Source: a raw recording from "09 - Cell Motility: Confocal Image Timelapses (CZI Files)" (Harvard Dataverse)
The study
Live cells with a constitutive red reporter were imaged hourly in hydrogels (3D culture inferred) in four sessions. Conditions are Control, Stiff and CondMed (inferred: untreated, gel stiffening, conditioned medium), each with three gels and three fields per gel. Species, cell type, gel composition, treatment timing and dose, and the meaning of hour 0 are not stated.

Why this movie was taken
It is one of many fields recorded for cell tracking, not chosen for what it shows; this is CondMed, gel 1, field 3. Both panels show one 639 µm field (confocal, 10x/0.30; 1.07 µm/pixel). Left, grey: red reporter, maximum projection of 27 planes (nominal step 5.67 µm), so depth is lost. Right: the same signal in red over brightfield, middle plane only, used to track gel drift. Nine frames, 1 h apart, labelled hours 37-45 (file clocks suggest about 2 h later). The brightest parts saturate; contrast is fixed within the movie. Drift in xy and focus is uncorrected: shared motion is gel or stage drift, and cells can brighten or fade by changing depth. Lack of red does not mean lack of reporter. Large round outlines are unidentified.

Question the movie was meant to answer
Do the red-reporter cells move or change shape over 8 h, beyond drift of the gel?

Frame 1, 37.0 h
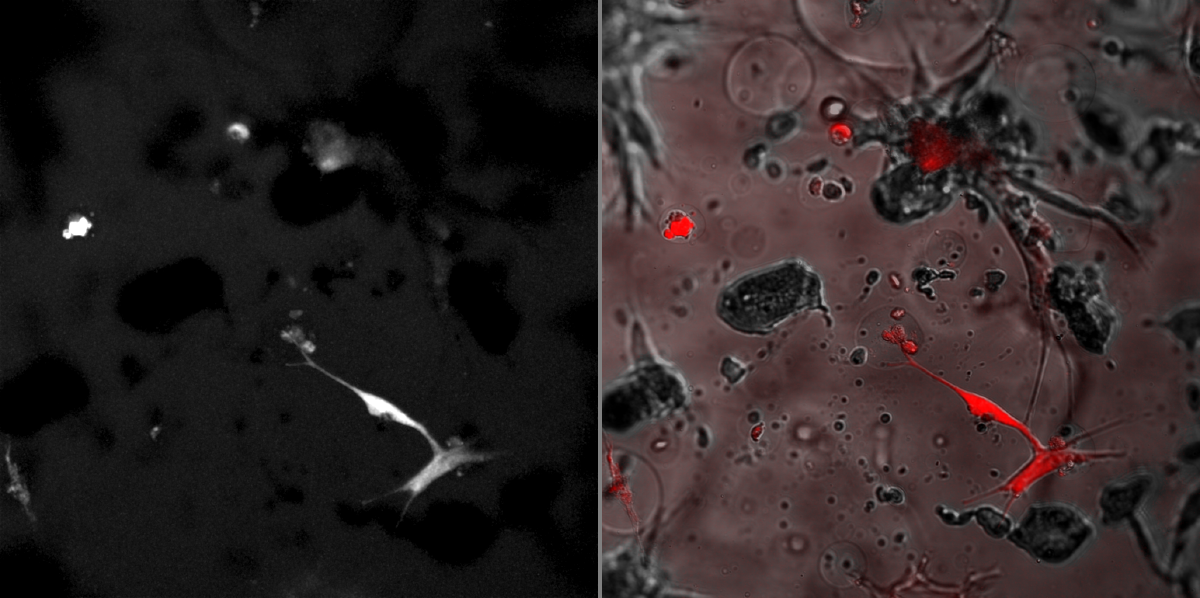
The red-reporter cells here are probably embedded in a 3D hydrogel, where moving means squeezing through or remodelling a mesh. In other 3D cultures, elongated cells do this by extending actin-driven protrusions, gripping the matrix through integrins, pulling with myosin and often cutting the matrix with proteases. The reporter shows cell shape, not this machinery. This gel is in the conditioned-medium group, whose secreted factors might alter motility, but a single field cannot test that.

At 37 h the cells are in very different states. One spindle-shaped cell has a swollen body and sends a thin process about 70 µm beyond it, toward a cluster of reporter-positive globules. Its other end meets a branched, multi-pointed cell. They may be two cells in contact or one cell with a narrow waist. Both shapes imply adhesion and tension in the gel, as does a third elongated, labelled cell lying across a round outline at the field's edge. Elsewhere, a compact, lumpy, very bright cell lies inside a round outline, and a smaller round one has no processes; they are unspread, and could be dying, but rounded cells without visible protrusions can also be motile in synthetic gels (HT-1080 cells, PMC3857815). The globules also sit in a round outline and could be cell fragments. A large spiky cluster has diffuse, weak reporter signal, while many dark bodies show none and could be unlabelled cells, aggregates or debris. One frame cannot show whether anything migrates.

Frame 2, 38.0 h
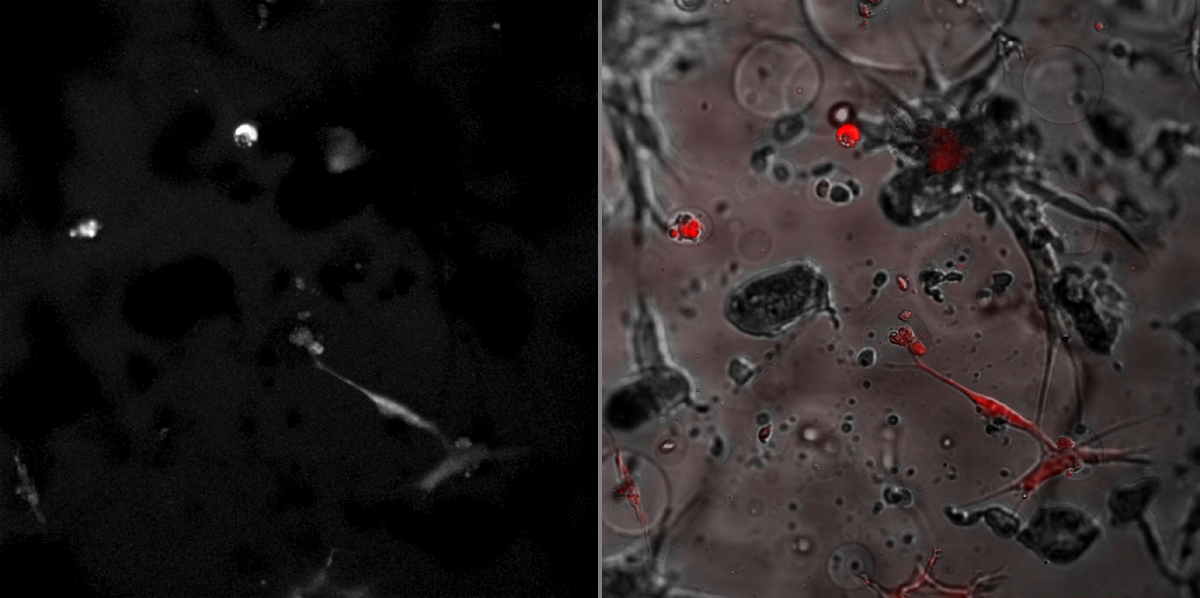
The elongated cells hold their anchorage over this hour rather than travelling. The spindle cell, its long process and the branched cell keep their arrangement, and they shift by roughly 10 µm together with unlabelled bodies and the round outlines, so the gel or stage probably moved and carried them along. Persistent processes fit sustained adhesion and tension, although force is not measured.

The spindle's body looks slimmer and its neck fainter, but both cells dimmed and the earlier signal was saturated, so real thinning is uncertain. The small globules beside the branched cell stay distinct while it fades. The round cell brightens, still without processes, the lumpy one dims, and a branched cell at the field's lower edge now shows clearer reporter where a similar shape already lay. With the brightfield focus also altered, such opposite changes fit a depth shift better than reporter gain or loss, though the projection leaves this unsettled. No cell has clearly migrated, divided or newly spread.

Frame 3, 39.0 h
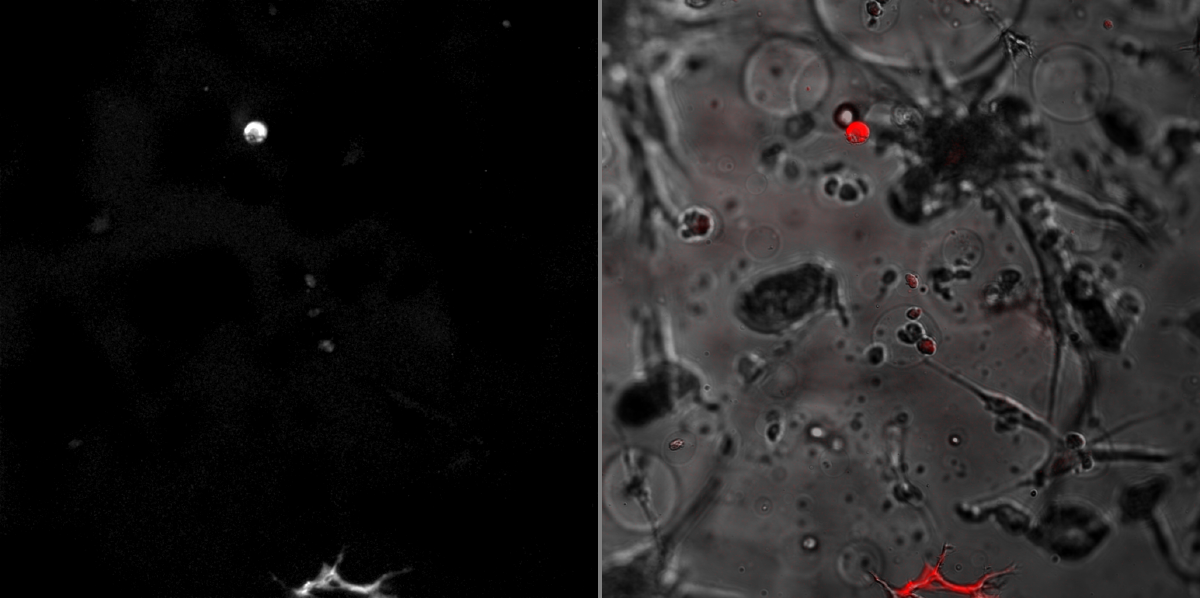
The spindle and branched cells appear to keep their anchored shape while losing almost all detectable reporter. In brightfield the long process still runs between the globules and the branched cell, so they have neither retracted nor crawled away; the roughly 10 µm shift is shared with the round cell and unlabelled bodies.

The lumpy cell also dims with its body still in place, and the spiky cluster fades. The lower-edge branched cell brightens sharply without obvious new arms, probably too fast for reporter synthesis alone. The round cell stays bright and unspread.

A depth shift explains these opposite changes best. The cells that fade, including the spiky cluster and the lumpy cell, also lose fine detail in brightfield, while the cell that brightens comes into sharper view, as expected if gel or stage moves in depth. The faded bodies remain recognisable because brightfield shows objects well outside the plane of focus; the depth that yields reporter seems shallower than the nominal stack. The diffuse background falls to nothing as well, but it does so at these hours in two other fields, one of them untreated, whose cells stay labelled, so this looks like an acquisition effect rather than reporter release. Membrane rupture could also leave an unlabelled, cell-shaped remnant, but nothing here requires it. No migration is evident.

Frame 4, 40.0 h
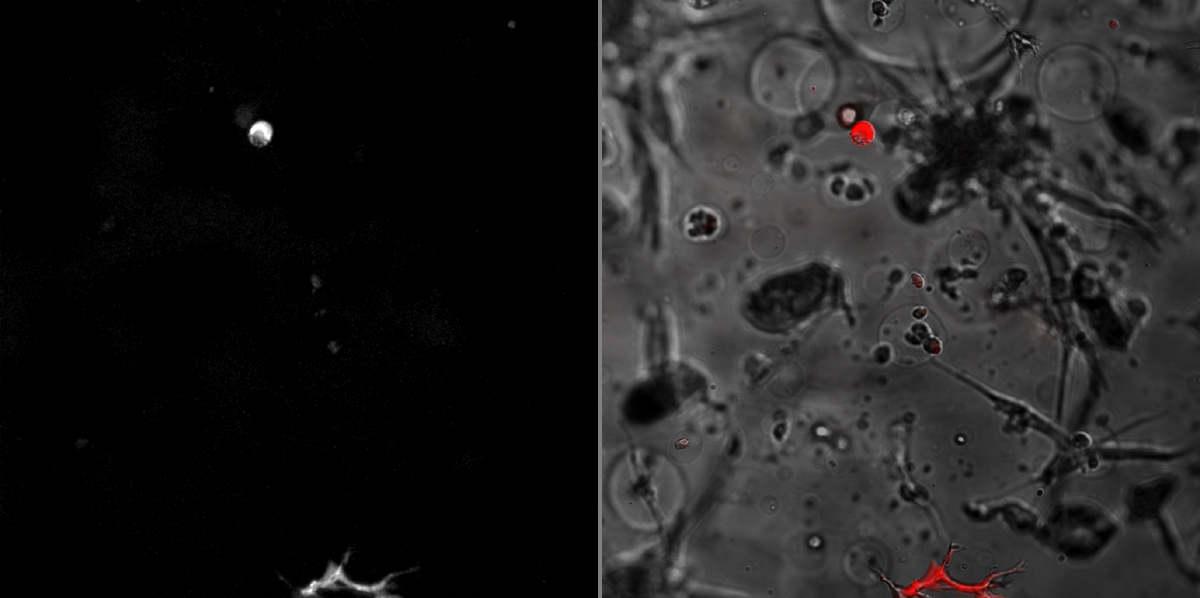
The branched cell at the lower edge keeps its arms extended and shows no net travel. It shifts by about 6 µm with the round cell, the long process and unlabelled bodies, so the gel or stage carried them together. Its sharp, tapering arms suggest continued adhesion, with an actomyosin cytoskeleton probably holding them under tension, while any small tip movements fall below what hourly frames can resolve.

The lumpy cell does not visibly break down further. Its dark lumps and outline keep much the same arrangement as an hour ago, and only a trace of reporter remains on the side that carried it. That loss fits the cell leaving the depth that yields reporter; membrane leakage could look similar, and nothing here tests death.

The round cell remains unspread. Its reporter fills one side more strongly than the grainy opposite side, a division present since 37 h, perhaps because vacuoles or granules exclude it there. The diffuse background keeps falling, so the weak globules' further fading need not be cellular.

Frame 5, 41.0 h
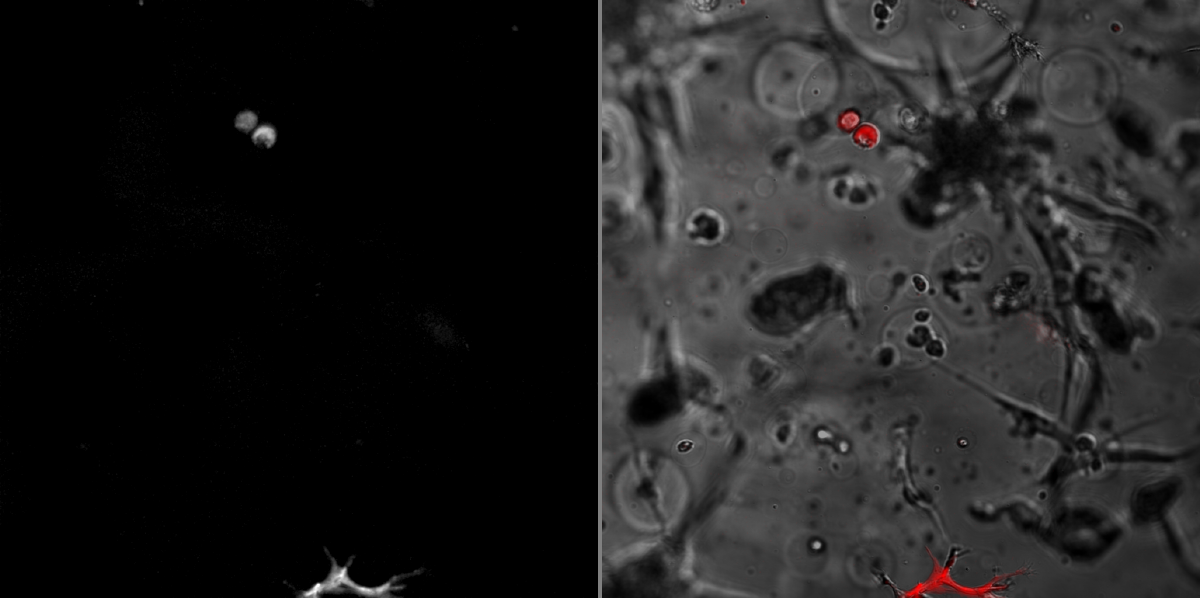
The reporter-positive round cell now has a labelled neighbour, but this is not a division. The neighbour was already beside it an hour ago, as a dark-rimmed, out-of-focus body with faint reporter haze. It now looks sharper and brighter, while its partner dims and gains a bright defocused rim. Such a quick rise in an existing cell, together with sharper focus, probably reflects a change in depth more than new reporter synthesis: the two cells lie at different depths and are being brought into view one after the other. The two stay at nearly the same spacing, rounded and without visible protrusions, so neither is visibly spreading or crawling.

The lower-edge branched cell keeps its arms, shifting only a few micrometres with surrounding bodies, again consistent with sustained adhesion rather than travel.

The lumpy cell's globules now look merged into a darker mass as its brightfield detail blurs, a focus effect rather than compaction. It and the globule cluster have lost nearly all detectable reporter while their bodies remain, leaving their viability unresolved.

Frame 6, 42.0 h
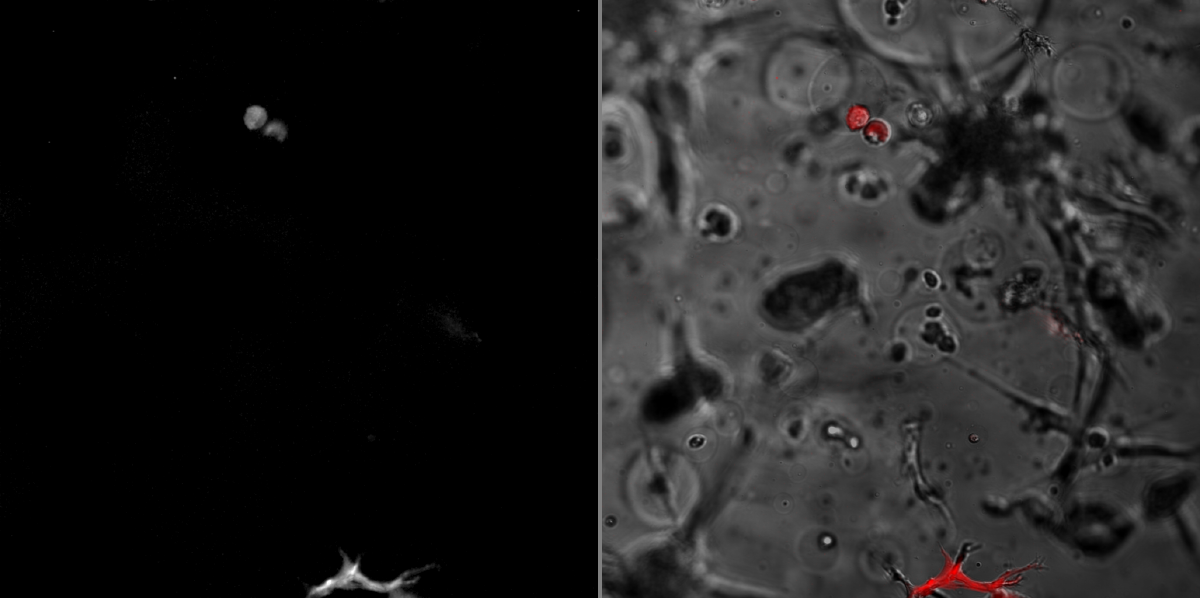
The two round cells remain unspread in the gel, but their reporter patterns diverge. The partner's reporter is now confined to one side and weaker, leaving its dark, granular zone more exposed at the opposite edge, while its outline keeps its size and the neighbour stays bright. The zone has been there since 37 h, so it is probably a real feature, such as granules or a vacuole displacing cytoplasm. Its apparent growth is better explained by depth: the partner's brightfield rim is defocusing just as the neighbour comes into sharp view, so a different level of each cell is being seen. Gradual leakage is possible but not needed. Neither cell extends a process, and both travel about 10–13 µm with the unlabelled bodies around them, so the gel or stage carried them.

The lower-edge branched cell drifts similarly with its arms still extended, again consistent with anchorage. Beside the dark strands below the spiky cluster, faint reporter sharpens into a short streak along an elongated body already outlined in brightfield, so this is an existing cell coming into view rather than new outgrowth.

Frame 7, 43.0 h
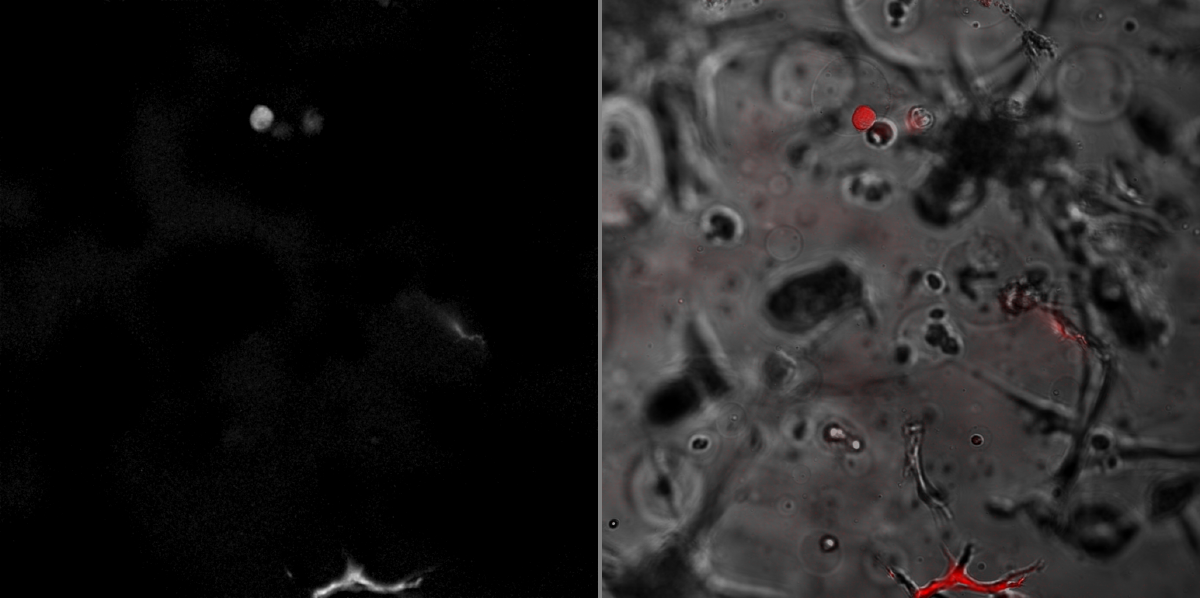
The round partner cell keeps losing its reporter within an outline of nearly unchanged size, leaving a dark, granular body with a faint labelled patch. Its touching neighbour stays bright and the diffuse background rises, so a field-wide dimming cannot explain the loss. The partner has meanwhile gone from a sharp body to a dark one with a broad, bright rim, a change of focus that the neighbour, at another depth, has not yet undergone. Departure from the imaged depth therefore explains the loss better than leakage through a damaged membrane, which nothing here tests.

A nearby granular round body, unlabelled an hour ago, now carries reporter along one side. Since its body was already there, this is probably an existing cell, or one overlapping it, coming into view rather than an arrival or uptake of leaked reporter.

Beside the strands, the faint streak sharpens into a bent shaft, and weak reporter extends to the lumpy, granular end joined to it. Both parts already lay in brightfield, which makes this one elongated cell being detected, not outgrowth. The lower-edge branched cell keeps its arms, with reporter now visible at a tip already present in brightfield. The few micrometres of displacement are largely shared, so no cell clearly migrates.

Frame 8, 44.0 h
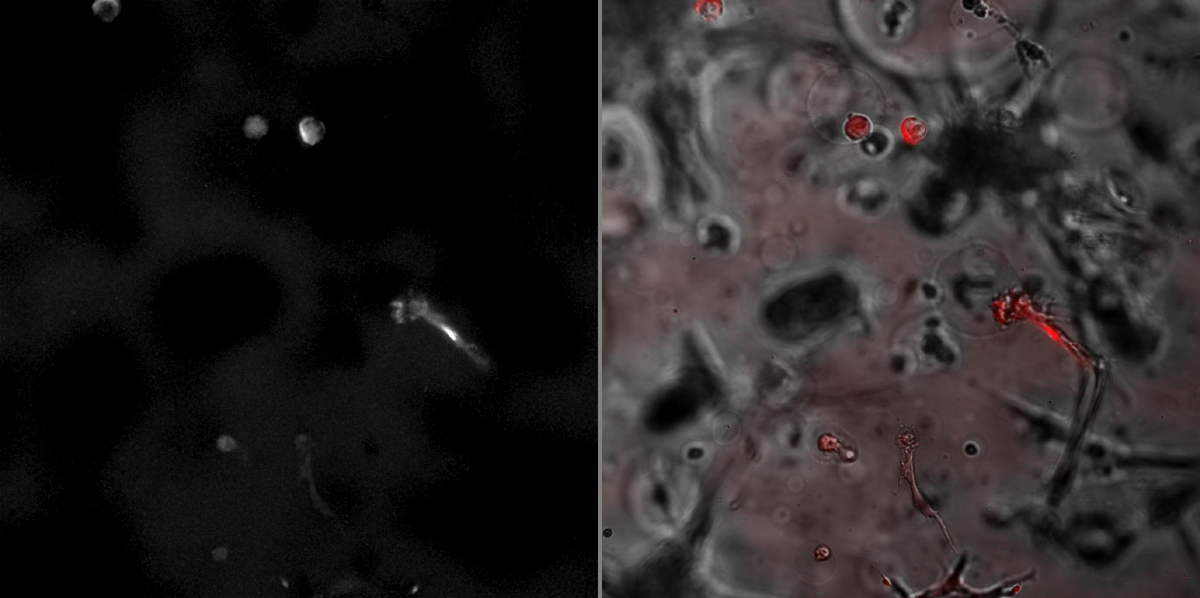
The elongated cell beside the strands now shows its full form, with a lumpy end and a shaft leading to the strand, both strongly labelled. Both parts were already visible in brightfield, so the cell did not grow out this hour. The lumpy end could be blebs, clustered protrusions or attached debris. The shape suggests an anchored cell, but its shift of about 10 µm matches nearby unlabelled bodies, so it has not crawled. This shift runs opposite to much of the earlier drift, as a stage or gel displacement would.

A curved, tapering cell and small round bodies near it also gain reporter where bodies already lay, just as they come into sharp focus, while the bright round cell dims and acquires a defocused rim. The lower-edge branched cell nearly loses signal, keeping a little at its arm tips, beyond what its drift toward the field edge explains. These opposite changes, each tied to focus, favour a depth shift over reporter synthesis or loss. The dark partner, now blurred, has no detectable reporter. The granular round cell now carries reporter through its body, so that signal is its own. It remains unspread.

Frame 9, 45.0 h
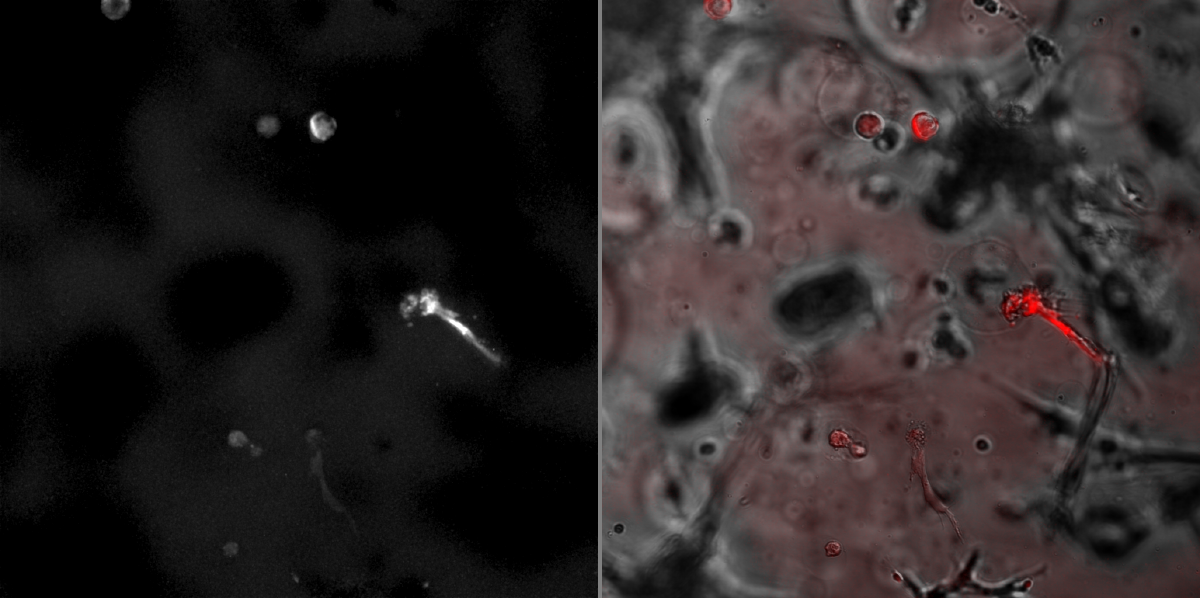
The elongated cell stays anchored while its lumpy end and shaft carry much stronger reporter. Both already had this shape in brightfield, so more of the existing cell has probably come into view. The shaft's reporter still stops near the bend where the dark strand begins, although the strand just past the bend is nearly as sharp in brightfield. The strand is therefore more likely another cell or material the cell grips than a labelled part out of range, though that is not excluded. Fine unlabelled threads beside the lumpy end persist, but their nature is uncertain.

The granular round cell remains bright and unspread while its labelled neighbour dims further. Near the curved cell, reporter becomes clearer in a small body already touching a round cell, so this is neither new budding nor division.

Labelled cells and unlabelled bodies share a displacement of roughly 12–14 µm. Across these 8 h, no followed cell clearly migrates or remodels its shape beyond gel or stage drift; small movements remain unresolved, and reporter changes alone cannot establish viability.

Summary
The labelled cells probably sit in a 3D gel, where elongated cells usually hold their shape through adhesion and actomyosin tension. At 37 h a spindle cell with a long process met a branched cell, while other labelled cells were rounded or lumpy. By 39 h both elongated cells had lost nearly all detectable reporter, but their outlines remained. The lower branched cell kept its arms through its bright period (39–43 h) and still had them in brightfield at 45 h, after its reporter had faded. Round cells stayed unspread. An elongated cell by the dark strands and a curved cell gained reporter at 43–45 h, where their bodies already lay. Cells and unlabelled bodies mostly drifted together, by roughly 50 µm in 8 h. The field also moved steadily in depth: cells came into focus one after another, carried reporter around that time and lost it as they blurred. This explains most of the appearance and fading. A dip in diffuse background at 39–43 h also occurs in two other fields at these hours, including an untreated one, so acquisition contributes too. No division, new spreading or confirmed death was seen.

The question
Partly answered. No followed cell clearly crawls or remodels beyond drift. The lower branched cell (39–45 h), the curved cell (brightfield 39–45 h) and the spindle's long process (37–41 h) show persistent shape. Displacement was not perfectly shared: between 37 and 45 h the bright round cell lags its dark partner by roughly 15–20 µm, and between 39 and 45 h the granular round cell lags the field by about 15 µm. Net displacement of tracked bodies across the field itself varies by about ±10 µm, so gel strain or depth-dependent drift could explain much of this. Slow movement is not excluded, since rounded cells without protrusions can migrate in synthetic gels (PMC3857815). Few cells stay labelled throughout, depth is lost in the projection, and one field cannot test the effect of conditioned medium.

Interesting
First, the touching round cells appear to turn around each other by an estimated 35–50° between 37 and 45 h. Most of this comes by 40 h, while one of them is out of focus; at 41–43 h, when both are clearest, their angle holds within about 6°. A tilted pair seen at changing depth is therefore the simplest reading, with slow cell movement or local gel deformation as alternatives. Tracking in 3D against embedded beads, with and without myosin inhibition, would test it.

Second, the dark partner loses reporter from one side at 41–43 h while keeping its outline. Its granular zone is there from 37 h and is probably real; the loss follows the cell going out of focus, so depth is the likeliest cause, with leakage untested. Membrane-impermeant dye, a vacuole marker and finer z-stacks would separate these.

Third, the elongated cell's shaft meets a dark strand at a bend (43–45 h), and its other end is lumpy with fine threads. It may grip another cell or matrix; the strand could be its own extension, but reporter stops where the strand is still nearly in focus. The junction is clear, its identity is not. Membrane, actin and matrix labelling would show which.

